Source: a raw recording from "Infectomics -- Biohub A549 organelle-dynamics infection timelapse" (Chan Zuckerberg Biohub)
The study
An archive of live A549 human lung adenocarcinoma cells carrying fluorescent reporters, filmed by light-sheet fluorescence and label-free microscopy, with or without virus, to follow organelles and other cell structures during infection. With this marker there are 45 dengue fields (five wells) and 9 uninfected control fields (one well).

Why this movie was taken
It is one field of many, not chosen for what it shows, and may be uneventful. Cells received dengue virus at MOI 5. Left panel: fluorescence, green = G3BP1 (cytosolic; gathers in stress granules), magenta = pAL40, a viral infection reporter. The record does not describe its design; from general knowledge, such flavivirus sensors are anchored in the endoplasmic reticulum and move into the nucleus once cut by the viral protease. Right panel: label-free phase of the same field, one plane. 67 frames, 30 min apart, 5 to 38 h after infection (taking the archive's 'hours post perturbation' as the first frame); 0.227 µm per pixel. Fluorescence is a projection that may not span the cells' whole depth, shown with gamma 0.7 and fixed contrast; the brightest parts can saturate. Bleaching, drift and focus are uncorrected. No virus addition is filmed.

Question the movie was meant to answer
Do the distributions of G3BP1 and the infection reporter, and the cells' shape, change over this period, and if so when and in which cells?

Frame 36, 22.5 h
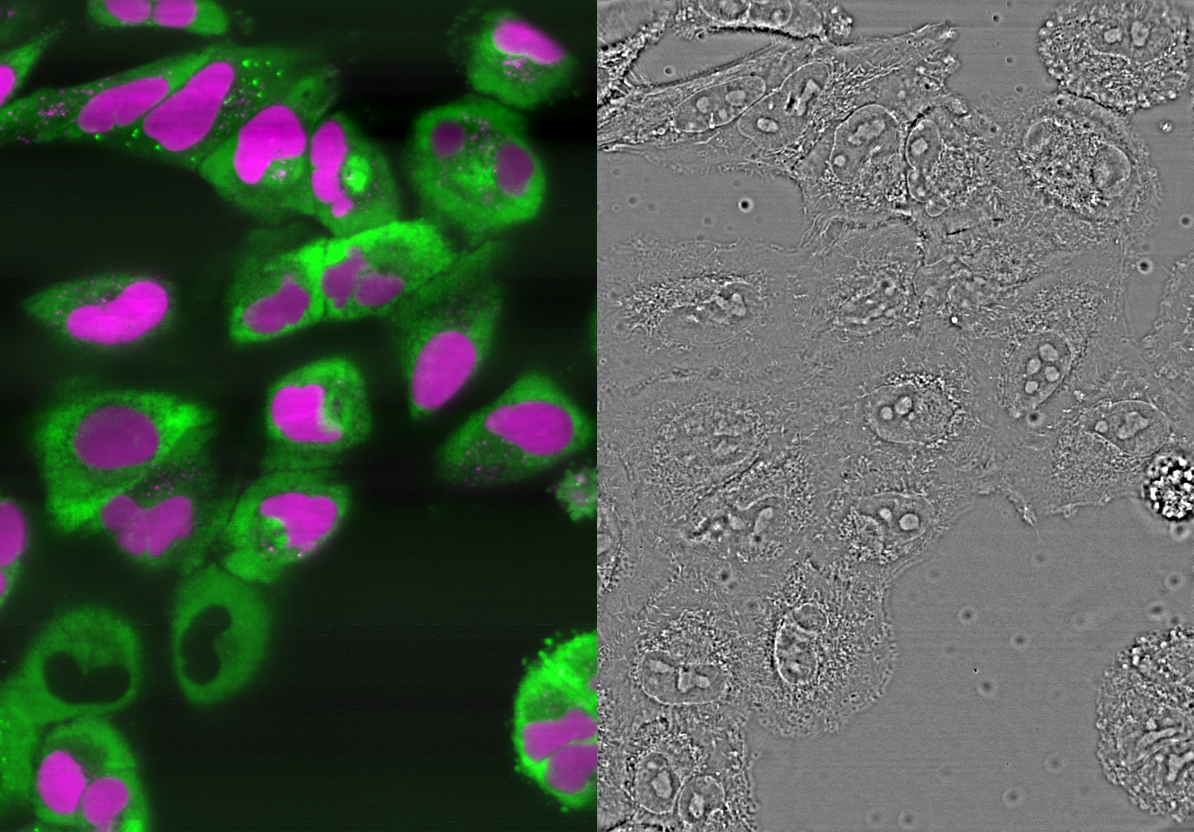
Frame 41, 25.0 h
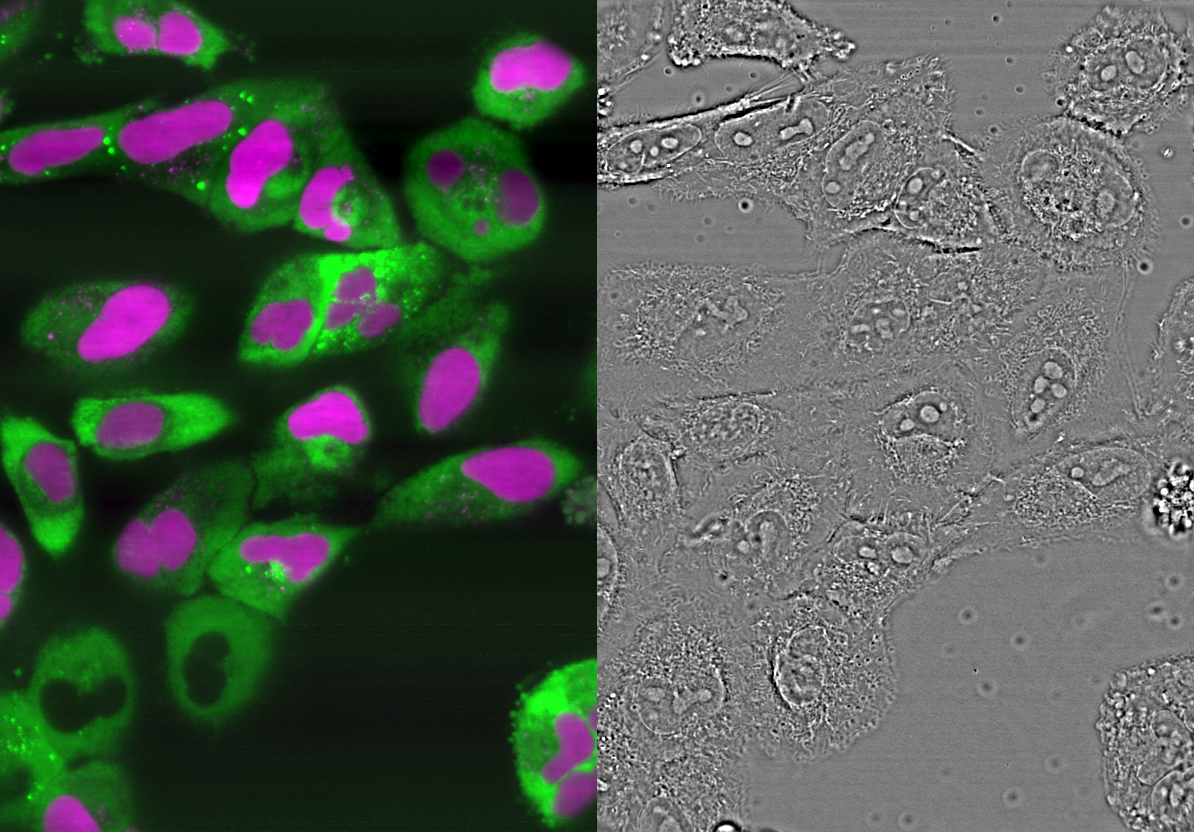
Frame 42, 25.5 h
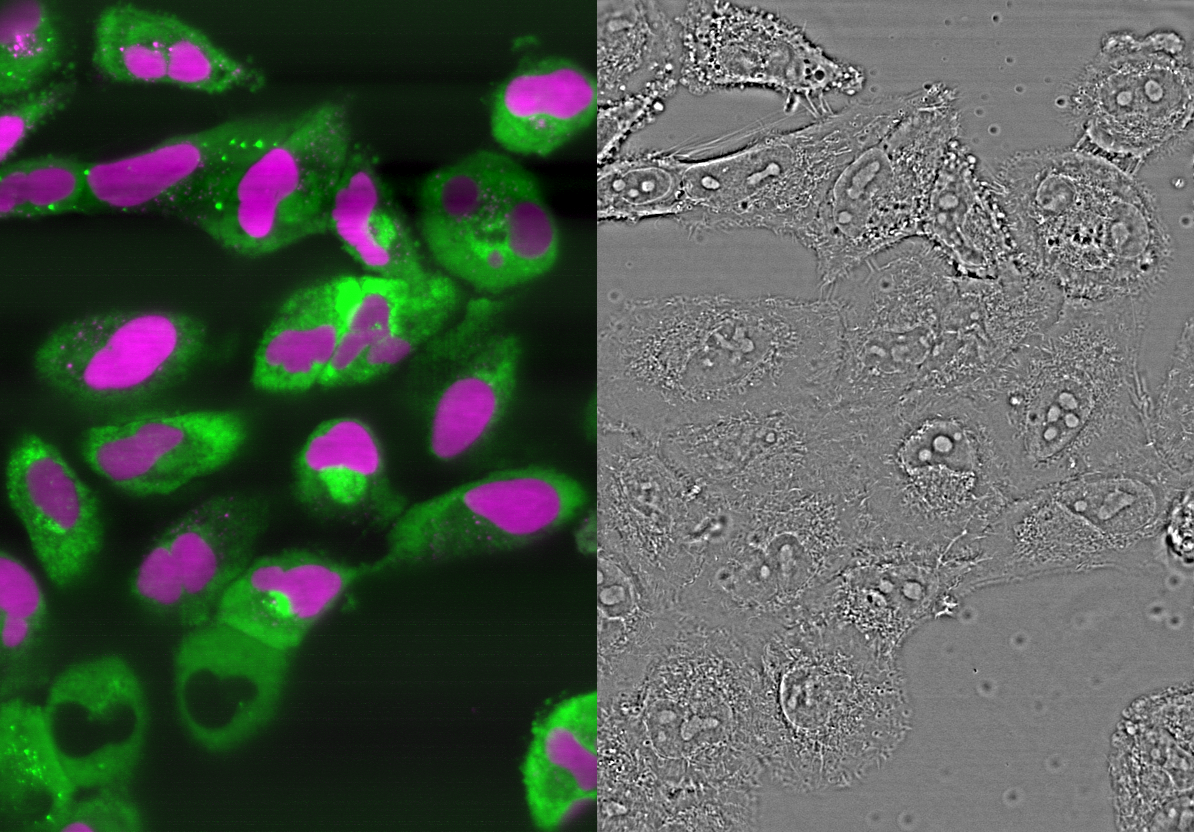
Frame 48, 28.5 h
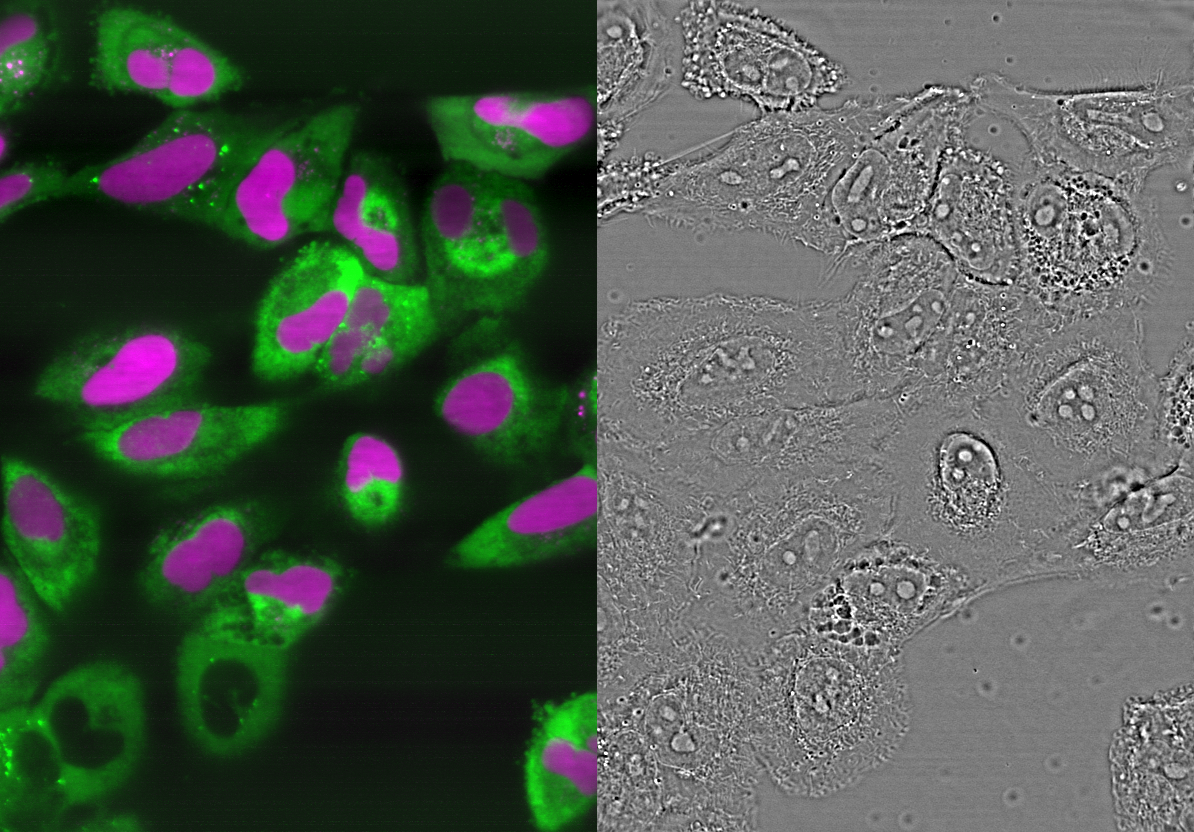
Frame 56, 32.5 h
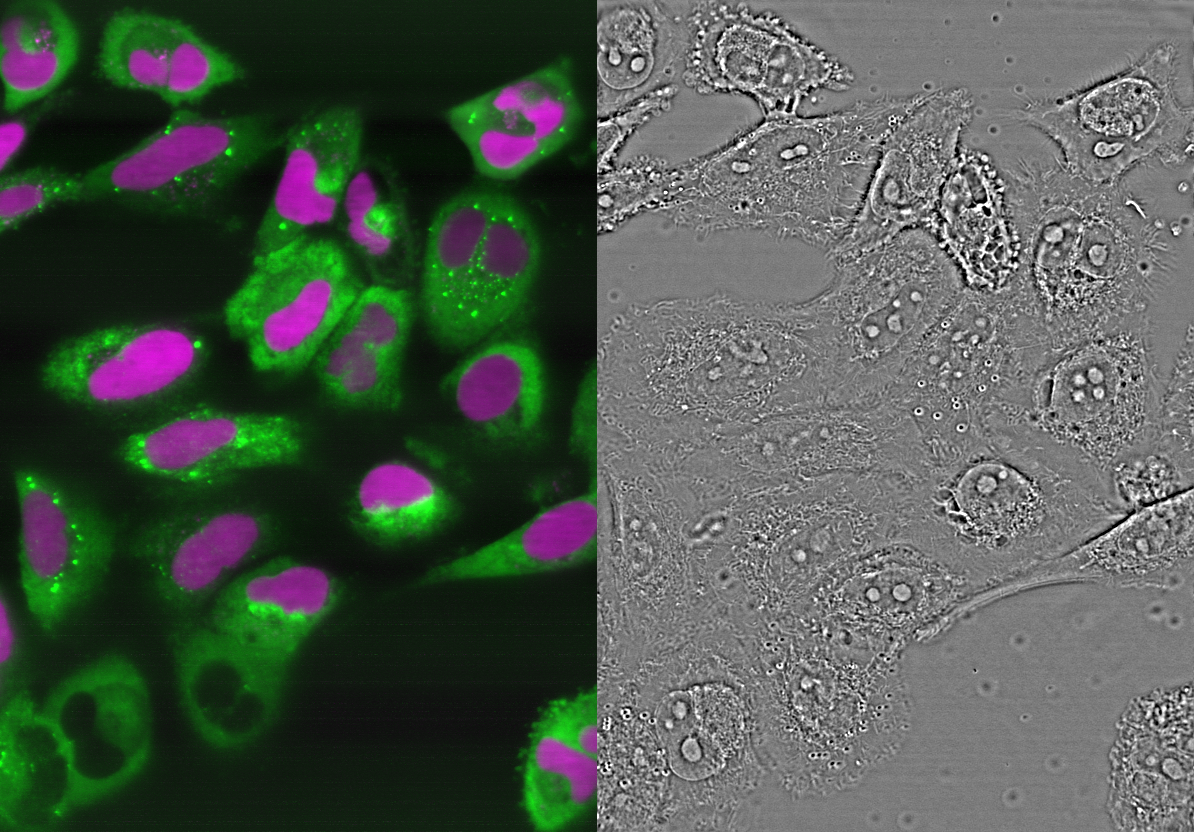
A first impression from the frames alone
One G3BP1-rich juxtanuclear compartment per cell remodels between patch, ring, cap and compact body while sitting in a nuclear indentation. Seen: in the inner-margin daughter G3BP1 goes from a soft pocket (21-22.5 h) to a sharp cap with a straight nuclear interface (26.5 h), a ring with a dark centre (28.5-29.5 h), a cap again (32-33 h) and a compact body at the nuclear pole (34-38 h). The narrow-nucleus cell shows a body, a ring and a persistent notch. Established: dengue and Zika replicate on perinuclear ER, and Zika replication sites can be ring-like and bend nuclei; G3BP1 binds viral RNA in some flaviviruses. Inference: the ring could be cytosol or G3BP1 around a centrosome/Golgi or membrane-packed replication centre. Long persistence and reshaping differ from the small dispersed foci. Cell rounding and local thickness could contribute, and viral identity is not shown.

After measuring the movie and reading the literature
G3BP1 patch beside nucleus changes shape during dengue
In two tracked cells in a dengue-infected culture, the stress-granule protein G3BP1 formed one large patch beside the nucleus that changed shape over hours; similar patches were seen in 3 of 3 other infected fields and in 0 of 2 uninfected fields, but whether they mark the place where the virus replicates was not tested.

What was not tested comes first: no viral, centrosomal or free-cytosol marker was imaged and no 3D stack was available, so neither the nature of the body nor its true concentration over local thickness is shown. Automatic scoring did not give a reliable frequency or onset.

What is seen: G3BP1, usually spread through the cytosol, gathers into one large patch against the nucleus, changing shape in 2 of 2 tracked cells. In the inner-margin daughter a pocket at 21 h becomes a body by 23.5-24.5 h, a cap at 26-27 h, a ring at 28-29.5 h, a mesh, a cap near 32 h and a polar body to the end. In the narrow-nucleus cell a body in the nuclear concavity becomes a ring or C at 24.5-29.5 h and then compacts. Return from ring to cap is thus one cell, which also contracts and fills with vacuoles; its cap is saturated, and its nucleus has no lasting notch. Nuclear solidity did not fall with time in four infected fields, so bending of nuclei by the body is not supported.

Similar bodies occur by eye in 3 of 3 other infected fields from three wells and in 0 of 2 uninfected fields from one well. Ten of 13 hand-placed measurements were 2-5.3 times the surroundings and three were 1.2-1.75; only five control points were usable, at 0.8-1.36. The points were chosen because bright. A nucleus-anchored score separated the main movie from controls but only weakly or not at all the others; B3 late equals control.

The likeliest explanation is the replication compartment. Zika's is a toroid around the centrosome, Zika and West Nile clusters form at the MTOC in A549 cells, and dengue uses perinuclear ER compartments. Nearest known is G3BP1 in Zika replication complexes in fixed cells; dengue RNA meets G3BP1 in puncta. Position, size, hollow centre and granular phase texture fit.

Could the projection have produced it? It can inflate brightness where a cell is thick, and probably does in the contracting cell; thickness remains the main rival. It does not readily make an unsaturated ring with a sharp edge, but a ring in projection need not be a true toroid. The selection of two striking cells also means that nothing here says how common the sequence is.

The record has no paper. What is left as new is narrow: live shape change of a juxtanuclear G3BP1 body in dengue-infected cultures, a new case of a known kind. Imaging with a free-cytosol marker, followed by dsRNA/NS3 and pericentrin staining, would decide it.

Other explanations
(a) Thickness in the projection: cytosolic G3BP1 piled up beside a rounded nucleus, about 0.22 as main cause. For: the inner-margin cell contracts while its cap is brightest, and cell thickness was never measured in infected or control cells. Against, by eye only: a sharp local edge and hollow shapes, and bodies in cells that have not rounded (narrow cell; several in A3, B2, B3). Near-nucleus total fell from 2314 (f36) to 1310 (f49) and returned to 2027 (f55), so neither simple redistribution nor constant total is shown.
(b) Aggresome, autophagic or Golgi-centrosome accumulation without replication sites, about 0.13; WNV/ZIKV clusters themselves have aggresome features, so this may be partly the same thing.
(c) Giant or merged stress granule, about 0.05. Against: several um wide, hollow at times, at least 17 h in the narrow cell; no stress-granule co-marker or inhibitor was tested.
(d) Ring centre is a vacuole: part of the answer in the inner-margin cell at f50-54; no matching phase vacuole at f48 or in the narrow cell, but phase is one plane and fluorescence a projection.
(e) Processing: saturation can flatten the cap and hide structure inside it, and gamma was undone only nominally. It cannot make the ring at f48-49, which is unsaturated. No formal duplicate-frame or splice test was run.

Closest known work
Nearest: PMC6613768 (opened): ZIKV, fixed Huh7; strong G3BP1-dsRNA colocalisation and G3BP1 in isolated replication complexes. Same: diffuse G3BP1 moves to replication sites. Differs: ZIKV, fixed. Left as new: live shape change in dengue, if the body is the compartment.
PMC13517270 (opened): ZIKV compartment toroidal in 96% with centrosome in the core; Golgi at surface/core. Same geometry; no G3BP1 in the passages read. It cites Buchwalter 2021, not opened.
PMC10754076 (opened): live ER clusters converge into perinuclear compartments in ZIKV; DENV also. ER marker, no G3BP1 in passages read.
PMC13288479 (opened): WNV/ZIKV MTOC clusters in A549; G3BP1 used as a stress-granule marker (about 30% of WNV cells).
PMC4081823 (opened): DENV-2 RNA colocalises with G3BP1 in puncta, fixed Huh7; not one juxtanuclear body.
PMC10830107 (opened): flaviviral RNA condensation by G3BP1; in SARS-CoV-2 G3BP1 is excluded from the replication organelle, a counter-example from another family.

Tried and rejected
Blob detector: 12-28 hits per control frame against 14-37 in infected fields; fired at cell edges; no discrimination.
Nucleus-anchored score. Peak over far cytoplasm: control median 1.95 (50 nuclei, f48 and f65; 10% above 3). Infected f45-51: main 4.84, A3 4.49, B2 4.86, B3 2.98. But f60-65 B3 is 1.91, no different from control, and infected fields were already 4.77, 4.99, 5.65 and 2.36 at f11-19, before the bodies, so this score follows cell shape. Peak over near cytoplasm: control median 1.69, 18% above 2.2. At f45-51 main 2.31 (54%), A3 1.76 (33%), B2 1.96 (42%), B3 1.71 (26%); at f60-65 main 2.42 (53%), A3 1.72 (35%), B2 1.86 (24%), B3 1.68 (26%). Only the main movie clearly separates by this score, and in A3 it hardly changes from f11-19 (28%). Control nuclei were hand-seeded and outlined differently, so the comparison is not like for like.
Hand-placed control points: 18 placed, 12 below 0.6 (mostly inside nuclei) and 1 undefined; only 5 usable, 0.8-1.36. 
Solidity: no deepening of notches with time.

